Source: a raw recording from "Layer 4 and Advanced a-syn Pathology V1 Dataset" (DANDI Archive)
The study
Alpha-synuclein preformed fibrils, which seed Lewy-like aggregates, were injected into mouse primary visual cortex (V1). Neuronal calcium was then imaged in vivo, in layer 4 at 3-6 months after injection and in other mice at a more advanced stage of pathology.

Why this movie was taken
It is one of many runs collected to follow V1 activity after injection, and was not chosen for what it shows. Live Scnn1a-Cre:GCaMP8s mouse 1095, 4 months after injection; the file does not say whether it received fibrils or was a control. Two-photon imaging of GCaMP8s, targeted mainly to layer 4 excitatory neurons, which brightens when they fire and does not label aggregates. Spontaneous run; no stimulus is listed. Left: fluorescence, fixed contrast, gamma 0.8. Right: same field, dF/F against each pixel's 30th percentile in this clip, 0% black to +108% white; fine speckle is noise, embossed edges are tissue motion. Raw rate 10 Hz, 4 frames averaged (0.4 s per movie frame), so brief events are blurred. The 59.6 s clip covers raw frames 29-628 of 3000, rigidly aligned, downsized and smoothed. Spatial scale not recorded; orientation may be rotated or mirrored.

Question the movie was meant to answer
What spontaneous calcium activity, if any, do the labelled V1 neurons show, and how is it distributed across cells and time?

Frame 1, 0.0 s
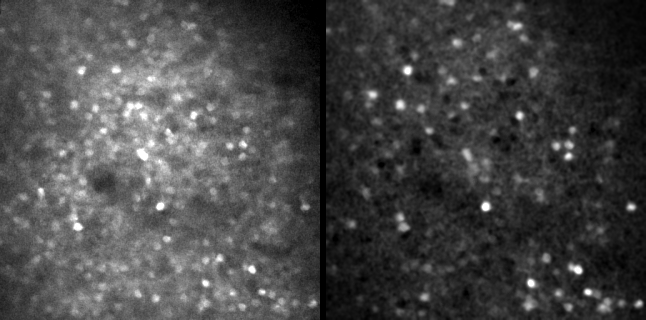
This is a living sheet of mouse primary visual cortex in which mainly layer 4 excitatory neurons carry GCaMP8s. In healthy cortex these cells receive thalamic input and pass it to neighbouring and upper-layer neurons. Spikes open voltage-gated calcium channels, calcium binds the sensor, and the soma brightens, then dims as calcium is pumped out. With no stimulus listed, the clip probes ongoing activity, which in V1 generally reflects recurrent drive, residual thalamic input and arousal. Fibril-seeded alpha-synuclein could disturb this balance, but this mouse's treatment is unknown and aggregates are unlabelled.

The network is already active, and sparsely so: among the many packed round somata, a few dozen stand clearly above their own baselines while most sit near theirs. The active cells are scattered, with small groups toward one edge and in one corner, so neighbours are sometimes raised together. Resting brightness is a poor guide to firing: the brightest central soma shows only a modest dF/F rise, probably because of high sensor expression or sustained calcium. The dark, cell-free round gap is probably a blood vessel in cross-section. One frame cannot tell whether these cells are starting, peaking or decaying, or whether they fired together.

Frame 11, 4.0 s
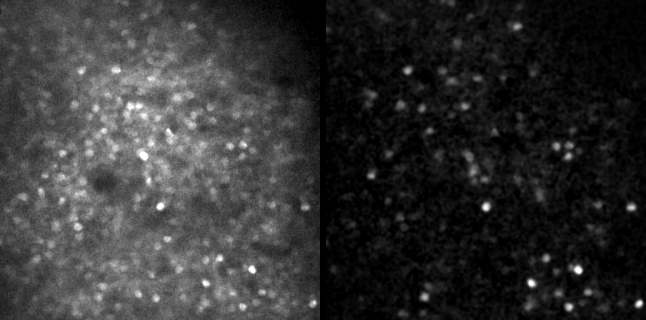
The cortex is firing cell by cell rather than in one shared burst. Near the left edge, one soma is quiet at 2.0 s, bright at 2.8 s and clearly fading by 4.0 s: fast calcium entry, probably from a short spike burst, then slower clearance and sensor unbinding. Another soma, up and right of the brightest central cell, was evidently already decaying at the start and is near baseline by 2.0 s. An upper-left cell dims, brightens again around 3.2 s, then falls, suggesting renewed firing.

By contrast, the right-hand trio and several cells in the lower corner stay raised throughout. Repeated spiking could hold their calcium up, but slow drift in focus could also keep them above baseline.

Between 3.2 and 4.0 s the diffuse signal between somata drops across the field. Neuropil, the mesh of axons and dendrites, may be losing shared input as network drive or arousal ebbs, though a small axial tissue shift could do the same.

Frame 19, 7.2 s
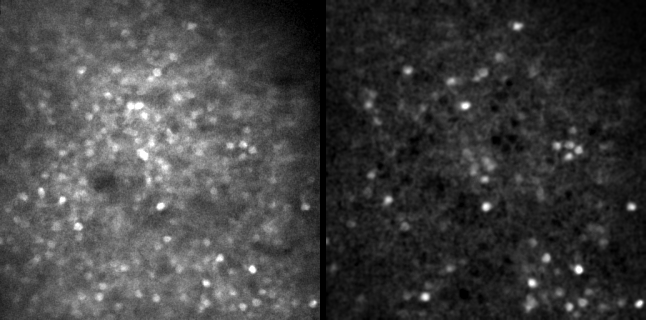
The network keeps swapping which cells are active. A fourth cell joins the right-hand trio around 6.0 s, and a soma below and left of the vessel gap brightens by 6.8 s. A soma in the upper middle climbs over about a second and then holds, suggesting continued spiking. Several upper-left neighbours fade meanwhile, as does one bright lower-corner cell, so this is turnover rather than one synchronous event. The joining neighbours might share excitatory input, but one onset cannot establish that.

The neuropil dip at 4.0 s proves brief: diffuse signal recovers by 4.4 s and stays above that trough, fitting fluctuating input or a passing tissue shift. Yet soma-sized patches right of centre fall below their own baselines as neuropil rises around them, and a wedge-shaped cell there fades. Those neurons may be quieter, but a slight change in focal depth could replace somata with neuropil, and probably contributes. Steady bright cells elsewhere limit how large such a shift could be.

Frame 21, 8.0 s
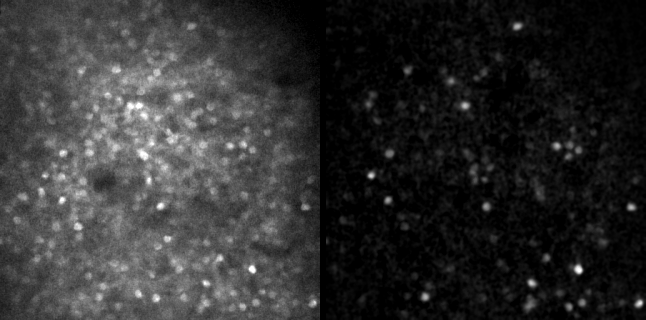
Two neurons left of the vessel gap brighten beside the one below it that rose earlier, but the imaged depth probably changes in the same step, so this is only fair evidence of firing. The outer cell, already moderately raised at 7.2 s, nearly doubles its dF/F by 7.6 s and is lower by 8.0 s, fitting a short spike burst. The one above it, which was also raised around 5.2-5.6 s, jumps back over that step and then eases. Shared input to these neighbours is possible. However, several somata right of centre and near the right edge that had sat at or below their surroundings also emerge between 7.2 and 7.6 s, as refocusing would produce.

Much of the rest then dims: the right-hand group, the bright upper-middle soma and one lower-corner cell all weaken. Neuropil falls across the whole field, mostly between 7.6 and 8.0 s, repeating the 4.0 s dip. The soma-sized patches right of centre and near the lower edge lose their below-baseline look, and somata there become distinct again. Somata recovering as neuropil falls favours a small focal shift over quieted neurons, so some of the dimming is probably not reduced firing. A drop in shared network drive could still contribute.

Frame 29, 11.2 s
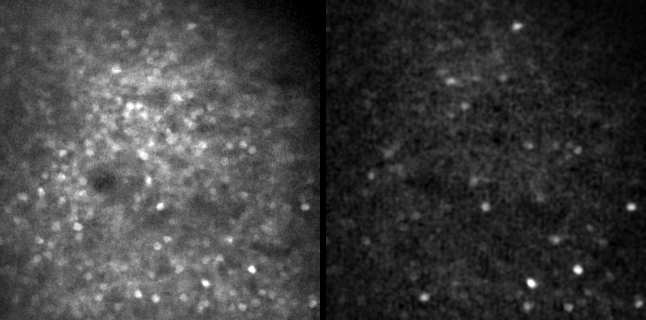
The three neurons around the left of the vessel gap end their burst together: all fade by 9.2 s, fitting calcium clearance after brief firing. The outer one partly brightens again around 9.6-10.0 s, so it probably fired again without the other two; that weakens the idea of one lasting shared drive.

The clearest new activity is a lower-corner neuron that jumps at 9.6 s, stays bright at 10.0 s, dims by 10.8 s and rises to its brightest at 11.2 s. Its equally exposed bright neighbour barely changes, and it stays high while neuropil falls at 10.0 s, which supports repeated spike bursts in that cell.

Neuropil swells around 9.6 s, ebbs, then rises across the field at 11.2 s. Some of the right-hand group and other somata fade into it, again pointing to a focal shift, though waxing network input or arousal could add to it. The upper-middle soma has declined gradually since 8.0 s, probably as its firing slackened.

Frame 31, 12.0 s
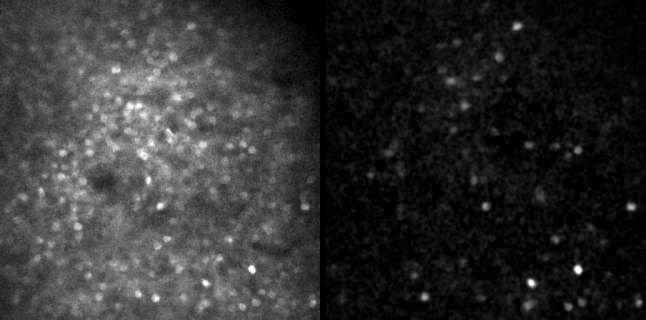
The network shows little new firing over this interval; most of the change is in the diffuse signal. Neuropil eases slightly by 11.6 s, then drops across the field by 12.0 s, while the right-hand group and several upper somata become distinct again. As at 8.0 s, this combination favours a small focal shift, perhaps with some loss of shared input. Near the wedge-shaped cell right of centre, a faint edge beside a darkened patch suggests the tissue also moved sideways, so that patch is poor evidence for neurons falling silent.

The best candidate for new activity is an upper neuron below the bright topmost cell: faint at 11.6 s, it becomes a clear round soma by 12.0 s. It probably fired, although refocusing could contribute because other somata sharpen with it. In the lower corner, one bright neuron eases while its neighbour strengthens despite falling neuropil, more consistent with cell-specific calcium than a shared burst.

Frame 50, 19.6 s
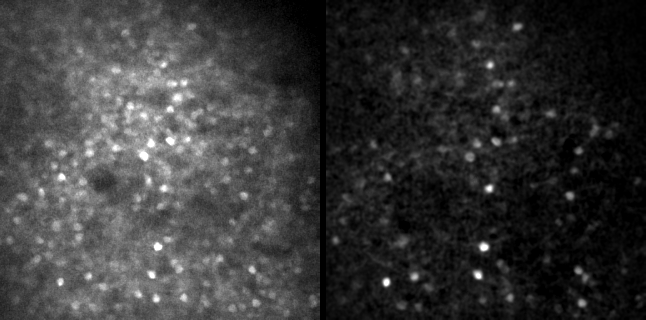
The visible set of active neurons changes largely in one step, between about 12.4 and 14.0 s, and then more gradually. A cell near the right edge and several lower-middle and lower-corner cells, raised for most of the clip so far, fall together while a dozen or more others emerge: an upper-central soma, right-hand somata and a third lower-corner cell by 13.2 s. The fine background texture of the tissue changes progressively over the same seconds, so slow drift in focal depth probably exchanged many of these cells, although some loss of drive and new firing could be mixed in.

Some changes look more cell-specific. The upper-central soma jumps by 14.0-14.4 s, sags near 15.6 s, brightens again at 16.8 s and falls by 18.4 s, suggesting renewed firing. In the lower corner, one bright cell declines from about 13 s and its neighbour only after 17.2 s. Three neurons in the lower left and lower middle build between about 13.2 and 17.2 s and remain high at 19.6 s, through falls and rises in neuropil, so repeated spiking is plausible. A neuron left of the vessel gap is brightest near 16.8 s, then dims.

Neuropil plunges by about 17% between 11.6 and 12.4 s, ebbs again near 18.0 s, and swells to 19.2 s, somewhat more in the upper and left parts, where several somata brighten too. That fits a modest shared increase in input, with some tissue shift. The upper neuron flagged at 12.0 s quickly faded, leaving its firing unconfirmed.

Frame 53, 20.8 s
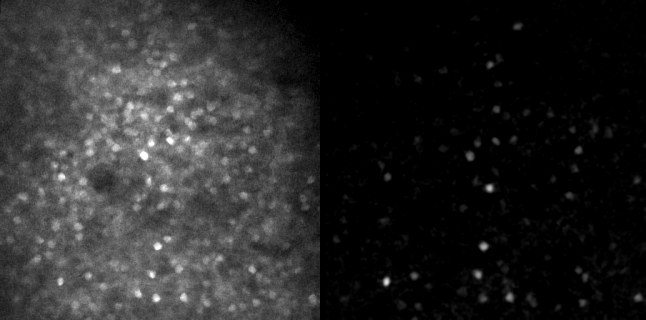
The network's brief swell around 19.2 s is already over. Neuropil falls in successive steps and is near its baseline across the field by 20.8 s, while several upper somata dim with it. Loss of shared input followed by calcium clearance would explain both. However, some upper somata become more distinct and the darkened patch on the right disappears, so returning tissue position probably contributes.

Activity above baseline is now confined to scattered neurons. The two lower-middle cells fade steadily, as expected if their sustained firing has slackened, whereas the lower-left neuron and the one below the brightest central soma stay comparatively high. That brightest central soma rises modestly to 20.0 s while neuropil falls, suggesting some firing of its own, and then eases. A neuron beside the bright upper cell appears at 20.4 s and largely fades by 20.8 s, too briefly to separate firing from movement. Near the lower edge, another soma strengthens by 20.8 s as its surroundings dim, making it a better candidate for new spiking.

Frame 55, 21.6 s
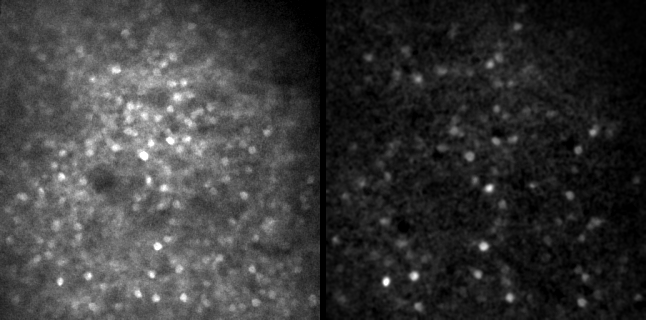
The network's diffuse activity climbs again almost as soon as it had ebbed: neuropil rises above baseline across the field at 21.2 s and stays up at 21.6 s. Renewed shared input or arousal could drive calcium into many axons and dendrites at once. However, small below-baseline patches open beside somata near the brightest central cell and on the right, while a soma just above and right of that cell and one left of the vessel gap fade into their surroundings. This again suggests a tissue shift, probably partly in depth, adding to the swell.

The strongest case for renewed firing is the lower-left neuron next to the persistently bright one. It is not newly recruited: it had been about as bright near 19.2 s and dipped by 20.8 s. It now rises in two similar steps, at 21.2 and 21.6 s, far more than the neuropil around it, as expected if its spiking resumes, although it fell and rose in time with the diffuse signal. Its neighbour stays high throughout. Several upper-left somata and one on the right also emerge, but with the background moving, their firing is less certain.

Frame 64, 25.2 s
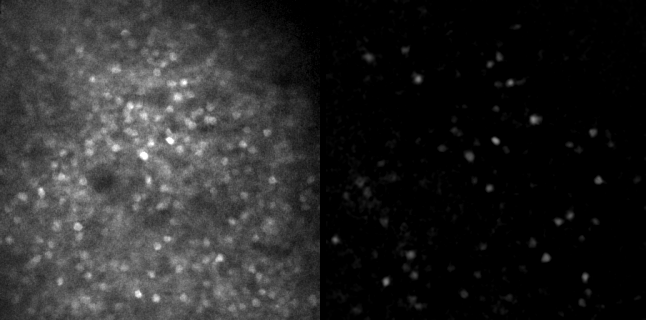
The network again passes its activity from one set of neurons to another. The lower-left neuron that re-brightened at 21.6 s is high until about 22.4 s, falls, partly recovers near 24.0 s and is low by 24.8 s. The lower-middle cell and the one below the brightest central soma also fade, consistent with reduced spiking and calcium clearance. The brightest central soma peaks near 22.8 s while neuropil falls, strengthening the case for its own firing.

Replacements switch on one by one. A right-of-centre soma and a lower-right one are faint at 23.2 s, clear by 24.0 s and still raised at 25.2 s; another on the right joins by 24.8 s. They persist as the background drops, so renewed spiking is likely. An upper soma peaks at 24.0 s and decays.

Neuropil swells at 22.0 and 24.0-24.4 s, then falls to baseline or below by 25.2 s. A soma below the vessel gap, darkened at 21.6 and 24.0 s, is bright again by 24.8 s. This again suggests focal shifts contribute to the swells, alongside any change in shared input.

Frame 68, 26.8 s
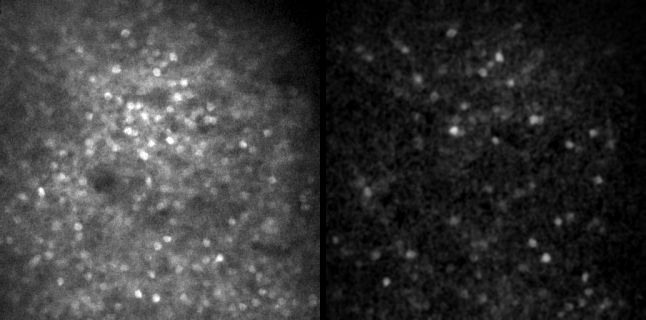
The network adds a strong new cell while its diffuse activity builds again. A neuron above and slightly left of the brightest central soma is faint at 25.2 s, clear by 25.6 s and near its peak by 26.0 s, then stays high through 26.8 s. It outruns the slower neuropil rise around it, so a spike burst followed by continued firing is likely. The brightest central soma fades over the same interval, fitting calcium clearance as its own firing ends.

In the upper field, one small group changes membership: its lower cell emerges by 26.0 s, its upper cell climbs until 26.8 s, and the one between them weakens. The topmost soma also emerges as a faint ring, as expected if GCaMP8s is kept out of the nucleus.

Neuropil rises stepwise across the field, possibly from renewed shared input or arousal. Streaks above and a darkened patch right of centre at 26.8 s suggest tissue movement contributes, leaving the weaker upper onsets uncertain.

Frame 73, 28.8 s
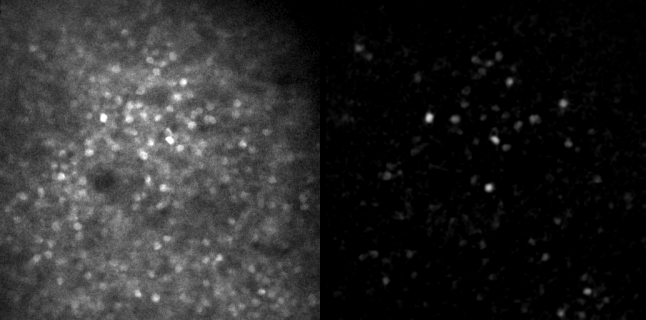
The network recruits new neurons in two waves. By 27.2 s, the upper-middle soma and the one up and right of the brightest central cell brighten while neuropil ebbs, so local spiking is more likely than the diffuse swell to explain them. A lower-corner neuron follows at 27.6 s. The cell that fired at 26.0 s fades, fitting calcium clearance.

At 28.4 s a neuron on the left of the central cluster jumps from near baseline to the brightest dF/F in the field. Two others, one right of the vessel gap and one on the upper right, rise in the same step. All three remain clear at 28.8 s as neuropil collapses across the field, supporting real firing, perhaps from shared input. However, the topmost soma and a lower-right neuron weaken abruptly during this step, so a focal shift probably exchanged some cells. The neuropil collapse could reflect fading network drive, tissue movement, or both.

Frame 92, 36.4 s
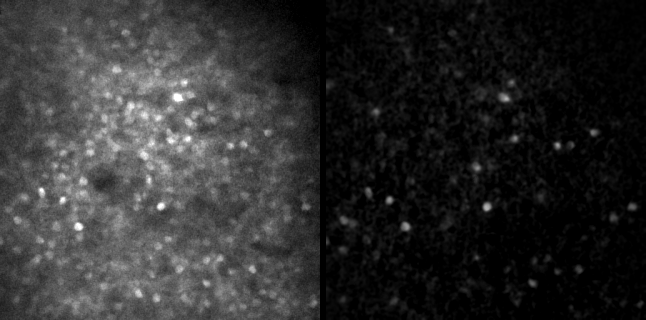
The network falls into its quietest state so far, then a familiar set of neurons reappears. The cells that peaked at 28.4-28.8 s fade by 30.0 s, as expected when calcium is cleared after firing. Neuropil is lowest at 30.0 s, and by 31.2 s almost nothing stands above baseline. Somata remain distinct in the fluorescence, so gross defocus is unlikely; a lapse in shared excitatory drive or arousal is plausible.

Neurons then emerge in turn: one near the right edge from about 30.8 s, an upper neuron right of centre and one in the lower left by 31.6-32.0 s, and one below and right of the vessel gap and another lower down by 32.4 s. They stay raised at 34.0 and 35.2 s, when neuropil is near baseline. Few were prominent just before the lull, but several, including the right-edge cell, the one below and right of the gap and the one lower down, had been raised for most of the first 12 s and lost around 13 s. The tissue's fine texture also moves back toward its opening appearance. So the imaged depth is probably drifting back to them, whether or not they also resumed firing. On the left, two more cells build gradually.

Neuropil swells briefly across the field at 32.4 and 36.0 s. A right-hand pair and nearby somata emerge with the later swell; shared input could recruit them, but a focal shift remains possible.

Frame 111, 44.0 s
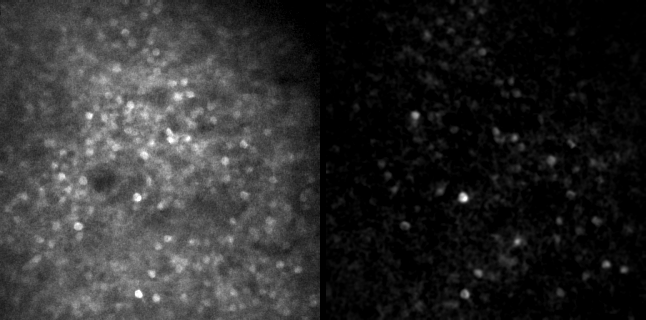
The tissue moves abruptly, probably as the animal moves, and the visible active set is replaced. At 37.6 s the lower-left cells are still raised, and a neuron just left of and below the vessel gap has joined them. At 38.8 s somata smear sideways, and the smear lasts until about 39.6 s. Many steady cells, including those below and right of the gap, in the lower left and near the right edge, drop together in that first 0.4 s and stay lost after the smear clears, so displacement in depth, not calcium clearance alone, probably removed them.

As the tissue settles at 40.0 s, a different set is bright: upper somata, a central pair, several lower-right cells and two near the bottom. Many then decay over 1-2 s, which fits a real burst of firing better than a static change of focus. Movement-linked arousal is one possible drive, but layer 4 excitatory cells in mouse V1 responded to running during visual stimulation and little in darkness [PMC5030095], and neither running nor lighting is reported here. The burst is not unusually broad: fewer somata stand out than in the opening seconds, and the neuropil swell is smaller than several before it.

By 41.6 s neuropil has collapsed, with another brief smear. One right-hand neuron, already rising at 38.8 s, decays gradually through 44.0 s, and a bottom cell stays high until 42.8 s. An upper-left soma switches on by 42.4 s, and a neuron below and right of the gap becomes the brightest by 44.0 s.

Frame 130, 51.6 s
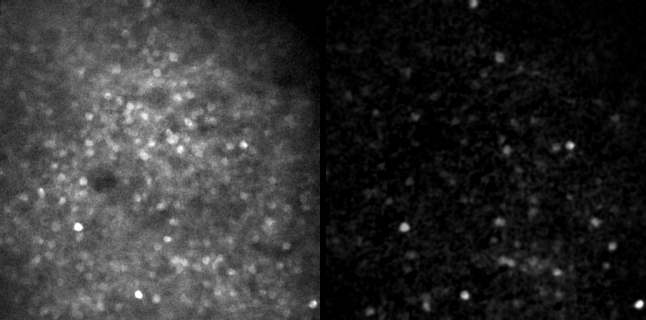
A broad set of neurons appears almost together, holds for several seconds, and thins in a second step. Between 43.6 and 44.8 s a right-hand neuron, central and lower-right somata and a bottom cell climb from near baseline, while some earlier cells fade; most then stay on a plateau to about 48.8 s. A shared excitatory drive could recruit them, but so abrupt an exchange, with some somata recovering from below baseline, also fits a new focal depth.

Later onsets are more individual and better evidence of separate firing. A lower-left neuron, only faintly raised at 44.0 s, is the brightest in dF/F by 45.2 s and stays high; two right-hand neurons strengthen at 45.6-46.4 s; a lower-middle one climbs and peaks near 48.0-48.4 s. The cell right of and below the vessel gap fades from 46.8 s, fitting reduced spiking and calcium clearance.

At 49.6-50.0 s the tissue smears again and the number of neurons standing out drops sharply, although the upper right-hand and corner neurons remain high. Slackening firing and displacement cannot be separated there. Neuropil, modestly swollen at 46.4-48.0 s, reaches a low at 50.8 s and recovers by 51.6 s. A top-edge soma, another upper one and lower-middle patches then appear as a central group, raised since about 45 s, largely vanishes. That exchange suggests a further tissue shift, so these onsets are uncertain.

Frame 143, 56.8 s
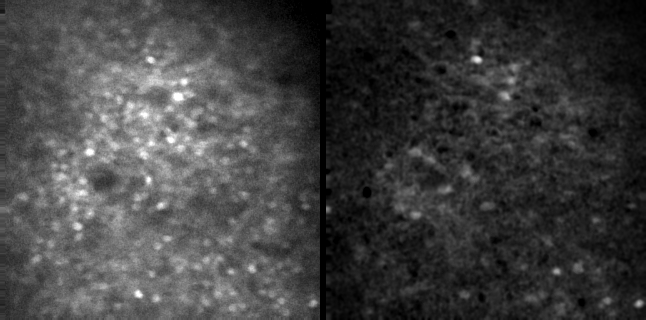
The network first shows a few sustained neurons, then tissue motion sweeps most of them from view under a rising diffuse signal. A central soma switches on sharply by 53.2 s and stays bright at 54.4 s, when neuropil is very low, so a spike burst with continued calcium entry is likely; it then fades. A right-edge neuron and a lower-right one strengthen in the same step as it switches on, so a common input or a small focal shift is also possible. The lower-left neuron stays high until 54.4 s and declines markedly by 56.0 s. The top-edge soma fades gradually through 54.4 s, making its firing at 51.6 s more credible than I suggested.

Embossed tissue edges from 55.2 s indicate motion, probably of the animal, and the lower-left cell and many others dim over the same second, so displacement as well as calcium clearance could explain their loss. An upper neuron brightens then and is still strong at 56.0 s, despite low neuropil, with a weaker cell just below, favouring real recruitment. By 56.8 s the diffuse signal swells across the field to its highest in more than 50 s, particularly around the vessel gap, and another upper soma appears. Few other somata rise with it. Arousal could load axons and dendrites with calcium, but round dark patches show that displacement again mixes with this activity.

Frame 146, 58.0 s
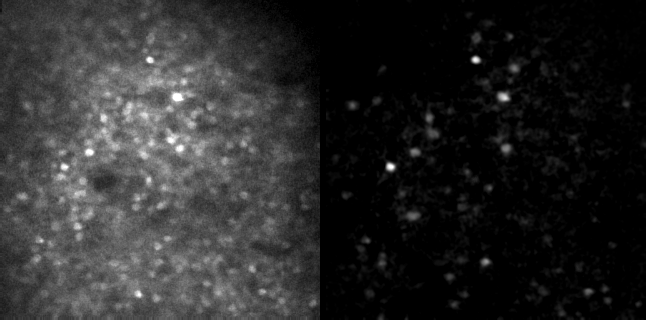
The diffuse swell breaks up into separate neurons whose calcium stays high. Neuropil falls stepwise to near baseline by 58.0 s, and the round dark patches and haze around the vessel gap disappear, so the tissue has probably settled back while any movement-linked drive wanes.

Firing continues in scattered cells. A neuron left of the vessel gap is near baseline at 57.2 s, jumps by 57.6 s and becomes one of the brightest in dF/F, fitting a spike burst. In the upper field, the soma that appeared at 56.8 s stays near its peak, and a bright one below it strengthens to 57.6 s before easing slightly. A lower-middle soma builds from 57.2 s to 58.0 s. Because these cells rise or hold as neuropil falls, their own spiking is likely, although refocusing could sharpen them. The upper neuron that brightened at 55.2 s, by contrast, fades steadily to near its surroundings, so its activation was brief.

Elsewhere, two lower-right neurons fade after 56.8 s, as another lower-middle one emerges. With the tissue moving, that exchange is less certain.

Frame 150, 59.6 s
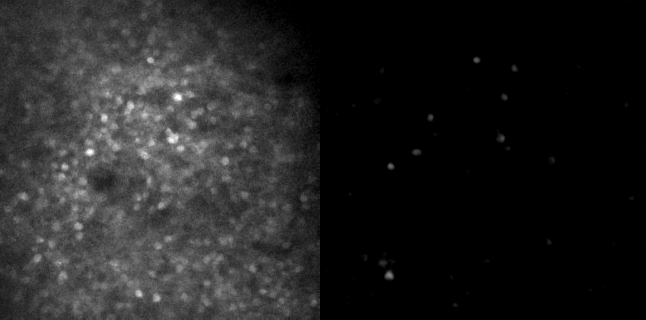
The network drops back to sparse firing as its shared signal collapses. Neuropil falls stepwise, and by 59.2 s it is about 17% below its usual level in every part of the field. Somata and the vessel gap stay distinct, so gross defocus is unlikely; waning drive or arousal could explain this, though so uniform a dimming might partly reflect altered light collection.

Single neurons still switch on against that fall. Two upper-left neurons strengthen at 58.8 s, probably from brief spiking, then fade. In the central pair, the lower cell declines while its upper neighbour rises and holds. Most convincingly, a lower-left neuron near baseline at 59.2 s is the brightest in dF/F by 59.6 s, fitting a fresh spike burst. The two upper neurons prominent at 57.6 s and the one left of the vessel gap decline in dF/F as the whole field dims. Calcium clearance may contribute, but the upper pair still stand out from their surroundings, so their firing need not have stopped.

The clip thus ends with scattered neurons active beneath a broad signal that motion often confounds. Nothing here links this pattern to alpha-synuclein.

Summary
This sheet of V1 contains mainly layer 4 excitatory neurons, whose somata brighten when spikes admit calcium that binds GCaMP8s and dim as calcium is cleared. Throughout, scattered neurons stood above their own baselines. Some rose within 0.4-0.8 s and faded over 2-3 s, such as a neuron left of the central cluster at 28.4 s; others stayed raised for many seconds, such as a lower-left neuron at 45.2-54.4 s.

The visible active set also changed in steps shared by many cells, near 13, 38.8, 44 and 55 s. The steps at 38.8 and 55 s came with tissue smear, and that at 13 s with a gradual change in fine tissue texture. After a near-silent moment at 30.4-31.2 s, several neurons prominent in the first 12 s reappeared. Slow and abrupt changes in focal depth therefore probably account for much of the turnover.

Diffuse neuropil signal swelled and ebbed by similar fractions across the field, even within the vessel gap, and had declined overall by the end. The largest late swell, at 56.8 s, came during motion and raised few somata. By 59.6 s the diffuse signal was low and firing sparse.

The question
The movie answers it partly. It clearly shows spontaneous somatic calcium activity: sparse, scattered and, within stable stretches, staggered in time. The strongest evidence is single cells rising while neuropil stays low or falls and neighbours do not change, as at 57.6 and 59.6 s, plus brief rises that decay over seconds, as at 28.4-30.8 s. Which cells take part over a minute is less certain, because the imaged depth probably moved; the frames at 12.0 and 14.0, 38.4 and 40.0, and 43.2 and 44.8 s show the set changing almost at once. How much of the diffuse swelling is shared firing is unclear, since out-of-focus light and overall brightness also enter it. Spike counts, event rates and true synchrony cannot be read by eye at 0.4 s per frame, and no effect of alpha-synuclein can be inferred.

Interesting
1. After tissue motion at 38.8 s, a lower-right and upper set brightens by 40.0 s and decays over 1-2 s, while the earlier set stays lost. Displacement probably removed the old set; the decay suggests real firing in the new one. Confidence is low to moderate. Layer 4 excitatory cells responded to running during visual stimulation but little in darkness [PMC5030095], so the cause needs running, pupil and lighting records, plus a calcium-independent second fluorophore to track depth.

2. The near-silence at 30.4-31.2 s ends with neurons from the opening seconds, not a new ensemble. Confidence is moderate to high for the quiet state and for the return of the same cells, and moderate that drifting focus brought them back, since fine tissue texture returned partway too. Test by matching each frame to a reference depth stack before asking whether ensembles recur across all 3000 raw frames.

3. Resting brightness and activity separate: one neuron near the lower edge is among the brightest somata for its surroundings, yet usually shows little dF/F, while its neighbour, equally bright at rest, more than doubled near 45-48 s. The quiet one may express more sensor or hold calcium high. Confidence is high for the difference and low for its cause. Test with a co-expressed reference fluorophore or calcium-lifetime imaging, then post-hoc phospho-alpha-synuclein staining of the same cells in fibril-injected and control mice.

